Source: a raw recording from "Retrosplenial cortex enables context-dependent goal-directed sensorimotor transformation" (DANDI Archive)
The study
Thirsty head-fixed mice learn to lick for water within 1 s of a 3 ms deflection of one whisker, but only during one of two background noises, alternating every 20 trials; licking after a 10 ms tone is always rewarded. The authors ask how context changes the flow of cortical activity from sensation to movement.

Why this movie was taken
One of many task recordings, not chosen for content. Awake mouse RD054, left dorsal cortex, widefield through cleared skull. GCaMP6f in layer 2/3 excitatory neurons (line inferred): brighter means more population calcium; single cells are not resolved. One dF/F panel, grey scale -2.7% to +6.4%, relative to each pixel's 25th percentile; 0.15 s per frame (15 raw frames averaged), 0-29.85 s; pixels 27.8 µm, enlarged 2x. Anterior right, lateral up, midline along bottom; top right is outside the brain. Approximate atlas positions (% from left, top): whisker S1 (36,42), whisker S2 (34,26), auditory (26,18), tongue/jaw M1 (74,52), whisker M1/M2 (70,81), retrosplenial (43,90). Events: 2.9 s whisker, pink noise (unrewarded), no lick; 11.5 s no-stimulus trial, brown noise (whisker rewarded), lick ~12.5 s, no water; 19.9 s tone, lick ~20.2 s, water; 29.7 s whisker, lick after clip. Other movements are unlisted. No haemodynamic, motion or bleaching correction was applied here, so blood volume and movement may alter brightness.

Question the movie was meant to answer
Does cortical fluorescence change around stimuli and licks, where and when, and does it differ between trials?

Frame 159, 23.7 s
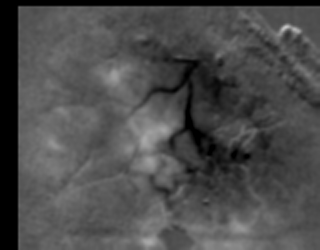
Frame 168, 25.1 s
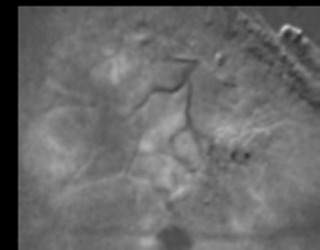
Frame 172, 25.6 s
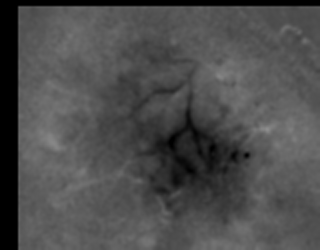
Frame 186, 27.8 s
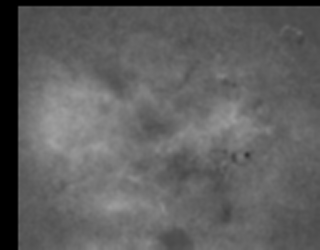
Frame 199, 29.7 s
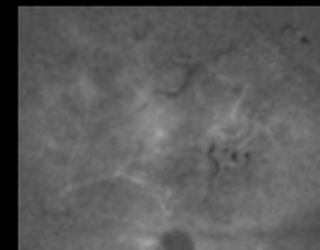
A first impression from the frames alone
Somatosensory cortex drops into a roughly 1 s, sharply bounded silence-like state after the reward period. Seen: brightness falls within one frame at 25.6 s. By 26.0-26.6 s a compact dark core fills limb cortex and much of whisker S1, while far frontal and posterior-medial cortex stay nearer baseline. More than 1% returns in one step at 26.7 s. The core is not branch-shaped, unlike the arterial tree. Known: blood volume usually changes over about a second or more, and GCaMP6f can follow abrupt changes in firing. Inference: neurons over a large territory may switch together into a low-firing state and back, resembling a local down state in an awake animal, with blood deepening the dip. The alternatives are capillary filling after the 24.6-25.2 s activity and clipping at the display floor. The abrupt onset and offset are the part that blood explains least well.

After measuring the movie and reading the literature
Sudden cortical dimming mixes activity pause and blood
A mouse's touch and limb cortex dimmed sharply for about a second, most likely because a burst of nerve-cell activity stopped while extra blood was also darkening the area, so the movie does not show that the region fell silent.

About five seconds after this mouse licked for water, its limb and whisker somatosensory cortex dimmed abruptly and recovered about a second later. Whether neurons fell silent cannot be tested here: there is no reflectance channel, no spiking, and the darkest part is clipped.

The dimming itself is real. Limb cortex fell from +2.15% to -1.87% between 25.35 and 25.65 s, reached the display floor by 26.1 s, and rose at least 1.6% in one frame at 26.7 s; whisker S1 followed without touching the floor, while retrosplenial cortex stayed above zero. Skull-edge flicker was flat at both steps, though a displacement had ended 0.15-0.3 s earlier. Two details fail. The border is no sharper than a blood-driven core in the GFP mouse (3.0-4.8 against 3.9-6.1 %/mm), and dark branching vessels are visible as the dip begins.

Blood can make such a patch. The one GFP movie, blind to calcium, develops a compact black limb-region core seconds after a rewarded lick, along vessels first, then filled in. It did not reproduce the speed: movement-free steps above 1% over at least 1 mm2 occur in 5 of 5 GCaMP movies and in 0 of 149 GFP frames. The recovery map also resembles the activity patterns at 15 and 28 s. The fast edges are best read as calcium: a movement-linked burst ending, then activity restarting, with blood adding depth.

Several measurements weaken this. The step contrast depends on threshold: at 0.5% GFP shows a few steps, and scaled to each movie's variability GFP has one fall while GCaMP movie 647 has none. GFP makes large steps with movement, and its deep trough began during movement, leaving only its slow recovery as a clean comparison. A larger burst at 15 s left almost no dip, and the 204 unclipped vessel pixels did not darken beyond their surroundings. These keep blood alone and true silence as minority readings.

The event is not unusual. Of nine troughs in four other GCaMP movies, five have both fast edges (three movies) and eight end in a fast rise (four movies), one of these at a whisker stimulus; one trough with both edges is from the same mouse without a recorded lick response. 

No passage found in the source paper describes it, and no mention of haemodynamic correction was found. GFP haemodynamic signals as large as sensor signals are published (PMC12119086), as is GCaMP contamination by haemoglobin (PMC5003860).

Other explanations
1. Local silence / down-state-like fall of L2/3 firing below rest, about 13%. For: fast, tissue-wide rather than vessel-led, fast recovery, both fast edges in 5 of 9 other GCaMP troughs. Against: depth is also produced by blood in GFP; the fall starts at a burst peak; zero is not a resting level. Untested: spikes, reflectance. 
2. Blood alone, about 12%. For: GFP core of the same region and depth class; one GFP mouse only, so its speed limits are poorly known; scaled test separates GFP from GCaMP only weakly. Against: limb fall of 4.0% in 0.3 s against at most 1.3% in GFP limb areas even with movement; motion-free GFP recovery slower (largest limb one-frame rise 0.76% at 17.85 s, a check, against at least 1.6% here). 
3. Movement or focus shift, about 5%. For: the brain settles at 25.05-25.35 s, just before; GFP shows movement steps. Against: edge index flat at both steps; the core lacks an embossed look. 
4. Clipping as the whole effect: rejected; unclipped whisker S1, S2 and visual areas also fall and recover.

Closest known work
Nearest: PMC12119086 (opened in passages): GFP widefield and two-photon imaging of mouse cortex. Same: calcium-independent changes as large as sensor signals, tied to behaviour and vessel calibre. Differs: V1/ACC, locomotion and visual events; no limb-cortex dip after licking. Left as new: only the description of this example. 
PMC5003860 (opened in passages): haemoglobin absorption contaminates GCaMP widefield signals multiplicatively and needs correction. Same mechanism; a methods paper, not this event. 
PMC6063730 (opened in passages): large slow membrane fluctuations in awake barrel cortex, smaller during active states. Related to the silence reading; cell recordings, no map. 
PMC12632314 (not opened): optogenetically induced ON/OFF periods in awake mice; induced, not spontaneous. 
PMC4922613 (not opened): local plus global haemodynamics in awake mouse visual cortex; a lead for the variable dip size.

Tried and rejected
Vessel contrast as a blood monitor: first version biased by clipping; unclipped version has only 204 pixels and is weak. Edge sharpness as a sign of neurons: rejected, the GFP core is equally sharp. Burst size as predictor of dip depth: contradicted by the 15 s burst. Link to reward: not supported, the same mouse has a 1.2 s trough with both fast edges at 17.4-18.6 s in a clip with no recorded lick response. Step test rescaled by each movie's variability: weakens the GFP/GCaMP contrast, since movie 647 also gives none. A fitted haemodynamic kernel was not attempted: no reflectance channel and clipped values.

